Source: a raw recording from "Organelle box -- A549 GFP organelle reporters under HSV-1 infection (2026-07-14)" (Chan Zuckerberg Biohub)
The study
Live A549 human lung adenocarcinoma cells, each well carrying one GFP-tagged organelle marker, are left uninfected or infected with mCherry-tagged herpes simplex virus 1 (HSV-1) at MOI 3 and imaged by spinning-disk confocal.

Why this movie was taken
It is one of 32 infected fields (wells C2, D2) with this marker; 18 uninfected fields (A2, B2) are controls. It was not chosen for what it shows. Top left: GFP, labelled EDC4 (P-bodies), but the name is doubtful: the pattern matches ATG101 (autophagosome formation sites) on other plates, so lines may have been swapped. Top right: label-free phase. Bottom left: viral mCherry, which fills infected cells. Bottom right: Hoechst (DNA). GFP is a maximum projection that may not span the cells' depth; the others are single planes. Seven frames at 0, 3, 6, 9, 12, 15 and 18 h after virus addition; 0.351 µm per pixel. Fluorescence is shown at fixed contrast with gamma 0.7; bright parts can saturate. Bleaching, drift and focus are uncorrected. Cells can move, divide or detach unseen between frames.

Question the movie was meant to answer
Do the GFP marker's pattern, cell shape, nuclear DNA staining and viral mCherry signal change over 18 h after virus addition, and if so when and in which cells?

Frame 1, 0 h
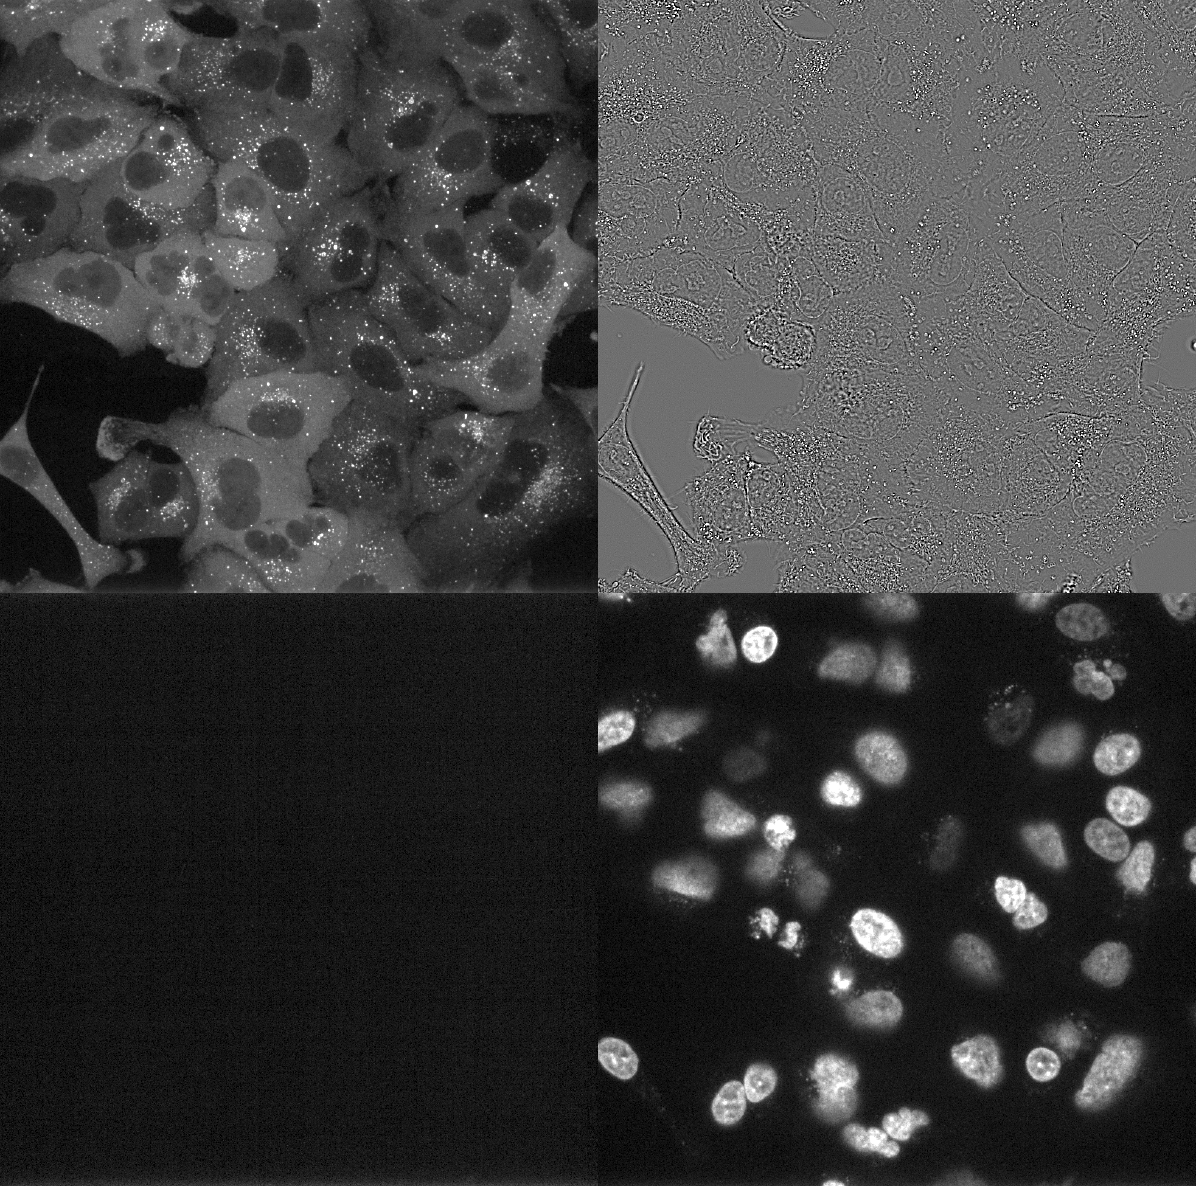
These A549 cells, an epithelial line from a lung adenocarcinoma, form a nearly continuous sheet in which each cell keeps its GFP-tagged marker partly dissolved in the cytoplasm and partly gathered into puncta. If the marker is EDC4, a decapping scaffold, the puncta are P-bodies holding repressed or decaying mRNA. If it is ATG101, a ULK1-complex subunit, they are sites where autophagosomes start, and this pattern alone does not decide between them. HSV-1 is known to deliver its genome to the nucleus, express genes in a timed cascade, replicate DNA in compartments that displace host chromatin, degrade mRNA through vhs and restrain autophagy through ICP34.5, so either structure could respond.

At 0 h no cell shows mCherry above background, as expected before viral genes have been expressed; virus may already be attaching unseen. Cells are mostly flat and joined, with a spindle-shaped one in the gap. Puncta vary from scattered to clustered beside the nucleus, and most nuclei exclude the marker. A rounded, granular cell at the gap's edge holds two bright DNA masses about 10 µm apart, with stray fragments around them and a GFP cluster beside each. It is probably ending a mitosis in which some chromosomes were missegregated, although early death could look similar. Several other cells have lobed or multiple nuclei, which uninfected fields also contain, so these abnormalities predate any viral effect. Dim, blurred nuclei probably lie outside the single Hoechst plane.

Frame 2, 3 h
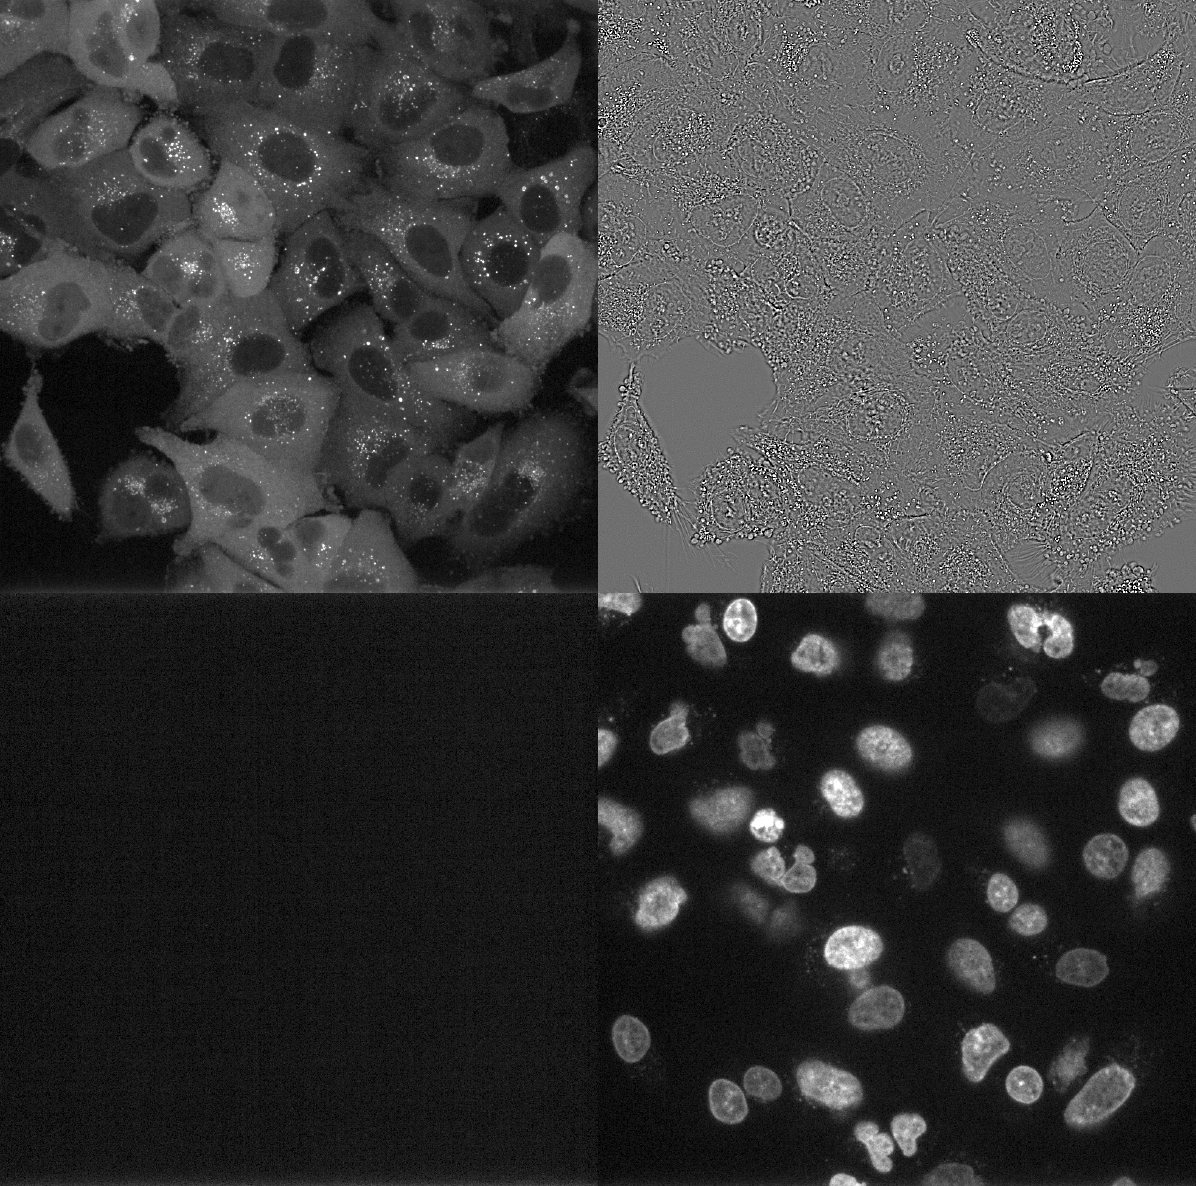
The cells show no recognisable viral protein or chromatin response at 3 h, but the sheet has stopped gaining ground. It covers slightly less of the field than at 0 h (about 87% against 89%), while four uninfected fields each gained 4 to 8 points by this time. The difference is small and cells moving across the field edge could contribute. No cell has mCherry above background. In other HSV-1 infections immediate-early and early genes are often active by now, so this may mean only that the reporter has not accumulated or matured.

The spindle cell in the gap has drawn in its long processes and become shorter, and neighbours have shifted and changed outline, consistent with ordinary migration. GFP-marked puncta persist in most cells, some ringing the nucleus. Fewer can be resolved than at 0 h, but uninfected fields lose some too, so neither P-bodies nor autophagosome sites have shown a response that can be assigned to the virus.

Many nuclei now show sharper chromatin and rims, but that mixed change could come from the focal plane. Where the rounded cell held two DNA masses, two adjoining flat cells now each carry a dim nucleus and their own puncta. This is what daughters respreading after division would look like, though three unseen hours leave room for cell replacement.

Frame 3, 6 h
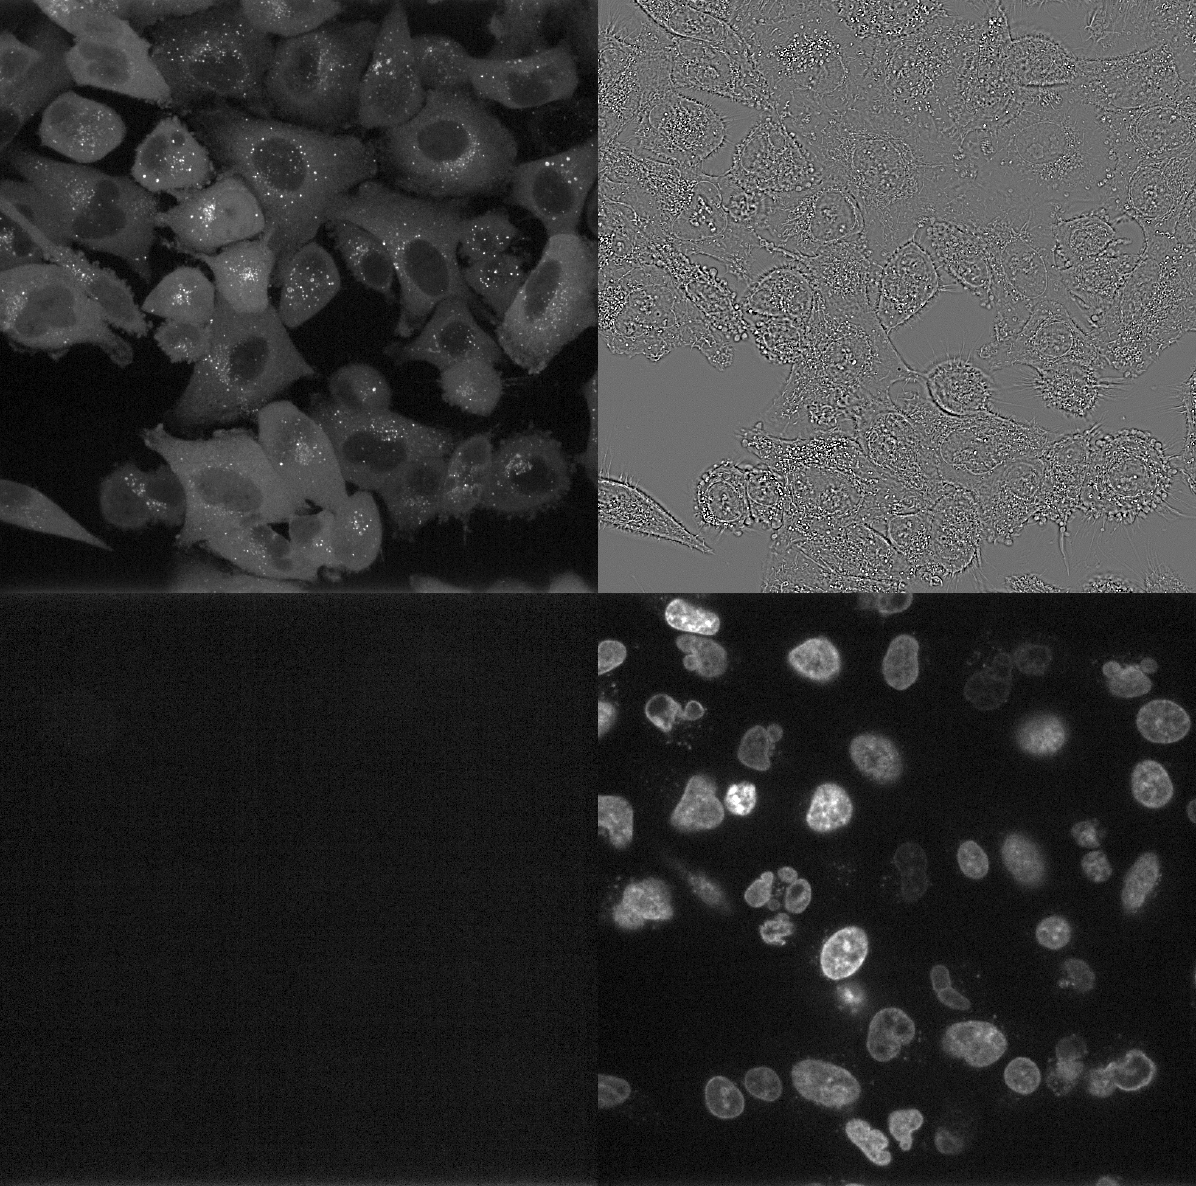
The epithelial sheet is losing cohesion and spread area, the first broad change that looks like an early cytopathic effect. Gaps have opened between formerly joined cells, several cells have rounded or become compact, and fine retraction fibres mark where their edges were attached. Cells now cover about 75% of the field, down from 87% at 3 h, whereas uninfected sheets imaged in the same way keep expanding. Retraction is therefore associated with exposure to virus and not with imaging or general handling; HSV-1 remodelling of actin and adhesions is a likely cause that nothing here reports directly.

Viral expression is just becoming detectable. A newly rounded cell at the upper left fills with very faint mCherry, and a touching pair near the top is at the limit of detection. The upper-left cell also has Hoechst-stained chromatin pushed into a rim around a dim interior, as does a cell at the lower right whose mCherry is not clearly above background. Growing viral replication compartments would do this. Most nuclei keep textured chromatin.

One cell at the right, which had a single large nucleus at 3 h, now appears to hold two small ones, probably from a nuclear division in this interval. GFP-marked puncta persist, but look finer or sparser in some spread cells and remain clustered in several compact ones. That mixed change does not identify the marker.

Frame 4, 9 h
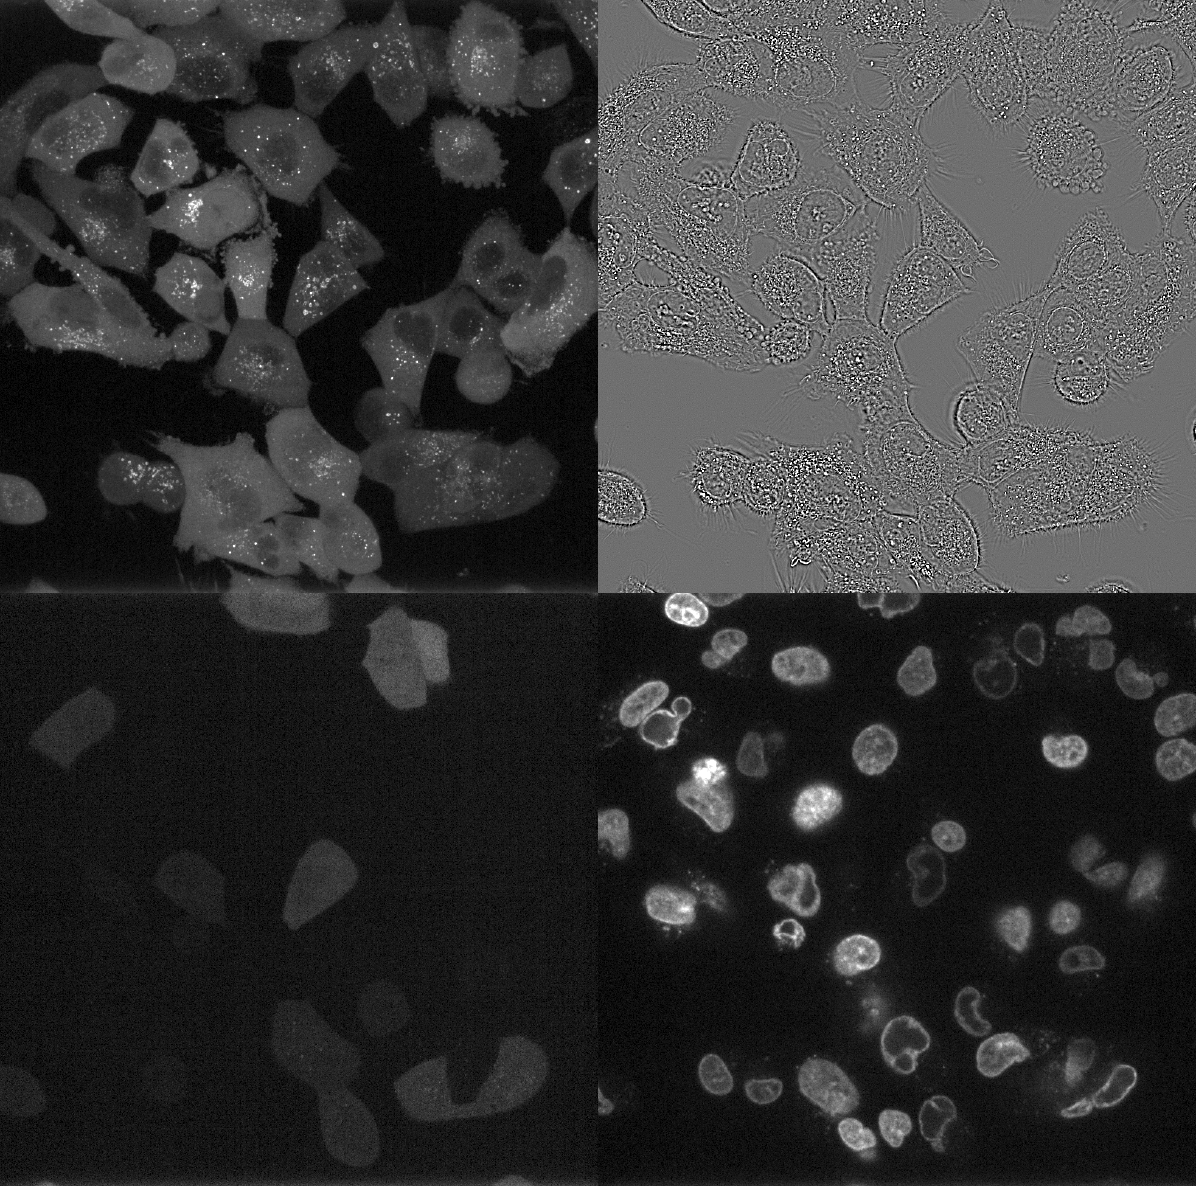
Infection becomes unmistakable in a subset of cells. About a dozen now accumulate viral mCherry at varied levels, and in most of them Hoechst-stained chromatin is pressed into a thin rim or crescent around a dim interior. The pairing of these changes strongly favours expanding viral replication compartments over a focus effect. Both rimmed nuclei flagged at 6 h now lie in plainly mCherry-positive cells. In the upper-left one, rim and first faint reporter were already together at 6 h, so these frames do not show which came first. Most mCherry-negative nuclei keep filled, textured chromatin, consistent with staggered infection.

The epithelium keeps retracting, from about 75% to 62% of the field, while uninfected sheets still expand. Yet two cells beside the upper right gap are compact and blebbed without mCherry, while several positive cells remain attached. Contraction belongs to the virus-exposed culture but does not track reporter cell by cell; infection still below detection, or signals from infected neighbours, could contract a negative cell.

GFP-marked puncta persist in positive and negative cells at similar density. The prominent clusters in some positive cells were already present at 6 h, so no infection-specific response is established.

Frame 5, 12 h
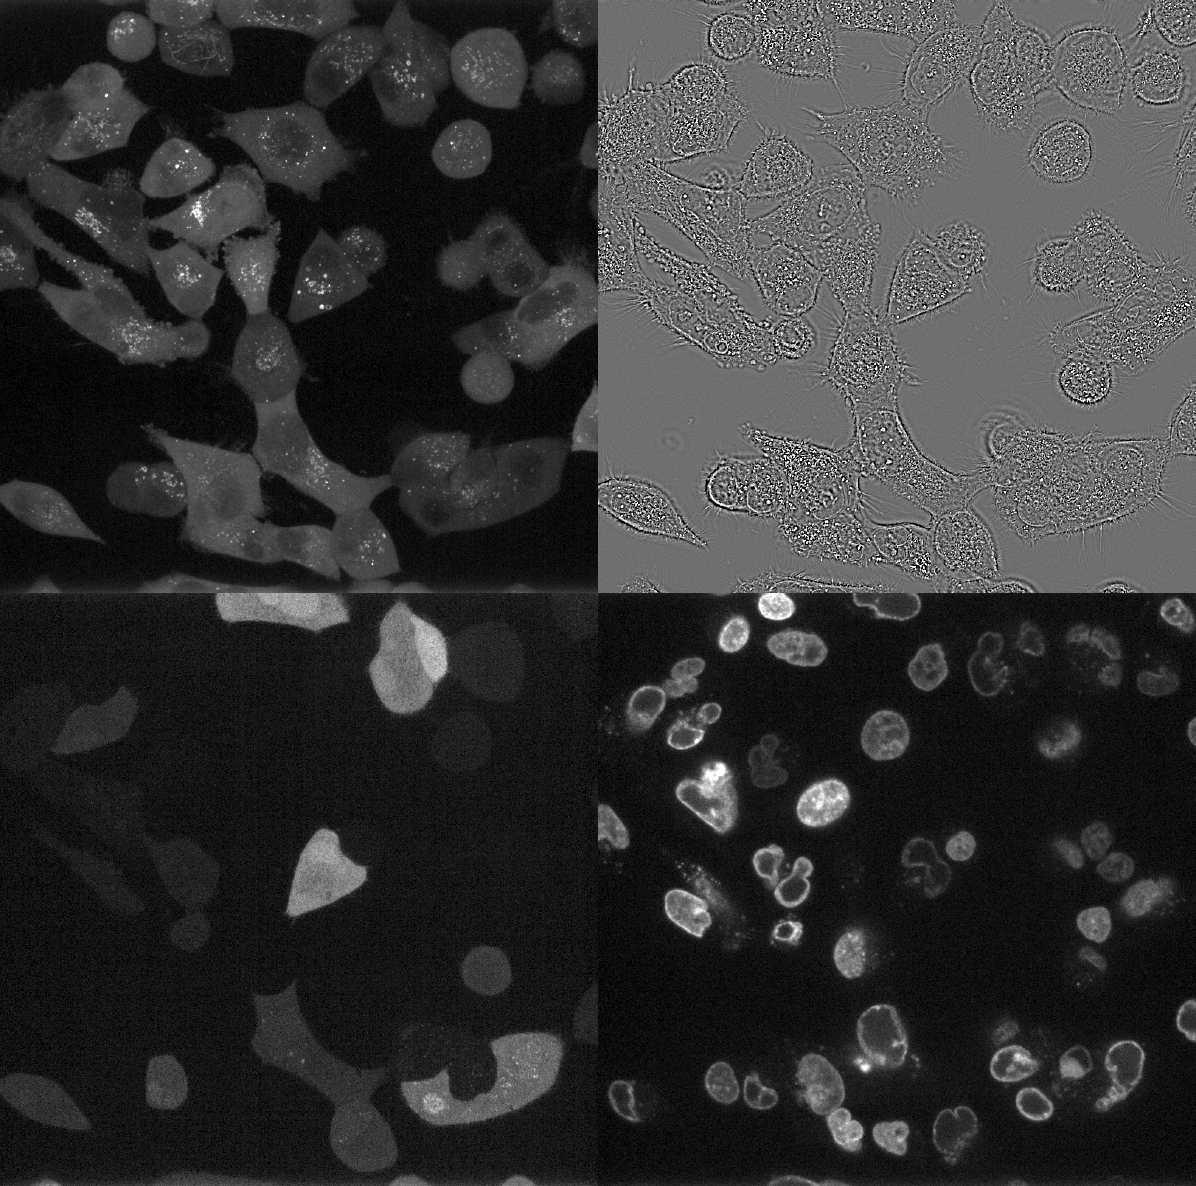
Infection is now advancing in early-positive cells and becoming detectable in others. The triangular cell beside the central gap gains mCherry about fourfold and the touching pair near the top also rises strongly, while the elongated cell in the lower centre roughly doubles and the upper-left cell barely changes, so reporter accumulation is uneven. Several upper-left cells and a round cell above the lower right cluster join the positive cells. The blebbed cells flagged at 9 h are now smooth, round and faintly positive; their contraction therefore preceded detectable reporter, which fits an infection that was under way before mCherry could be seen.

Several nuclei that had filled chromatin at 9 h, including the heart-shaped one at the upper left, now have bright rims around dim interiors, consistent with growing replication compartments. One lower right cell also shows granular mCherry concentrated over its rimmed nucleus; the cause is unclear.

Cells at the right retract further, but a positive cell at the lower left elongates, so rounding is not universal.

GFP-marked puncta persist in bright cells, coarse in the triangular one as before. One mCherry-negative cell near the top shows thread-like GFP, an isolated change that does not identify the marker.

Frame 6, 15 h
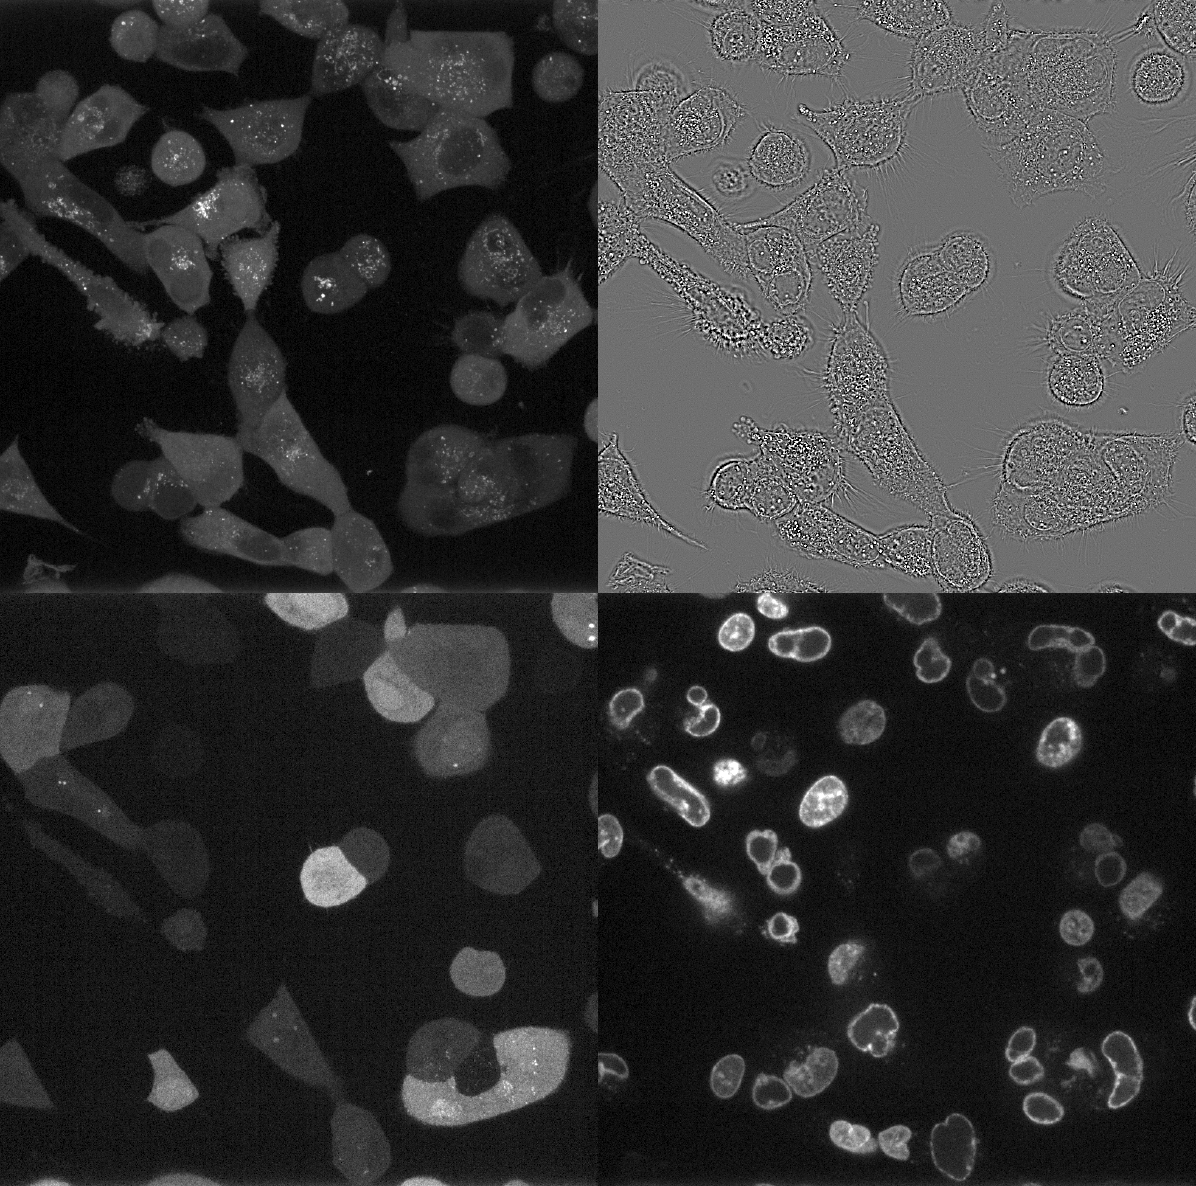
Viral expression becomes detectable in most of the remaining sheet, about two thirds of the area still covered by cells, with host chromatin retreating further. Delayed expression from the original virus and second-round infection would look alike here; in fibroblasts, new HSV-1 infections at 8 and 11 h were attributed to progeny virus (PMC6570482). mCherry climbs in a group at the upper left and in part of the lower right cluster, and becomes clear in a large cell at the right. The thread-bearing cell near the top is now faintly positive, its textured nucleus has become a rim, and its GFP threads are no longer evident. A round cell at the upper right is just detectable.

The two round, faint cells at the upper right appear to have respread into angular, flat cells while their mCherry increased, so contraction can reverse during infection. The triangular cell instead rounds as its mCherry nearly doubles. At the left, one narrow, ragged cell remains attached, with diffuse Hoechst staining like that it already had and slowly rising mCherry; its broader, mCherry-negative neighbour has detached or contracted against it.

Bright mCherry specks now appear in several positive cells, perhaps reporter aggregates or viral assemblies. GFP-marked puncta persist, including coarse ones in the newly rounded cell.

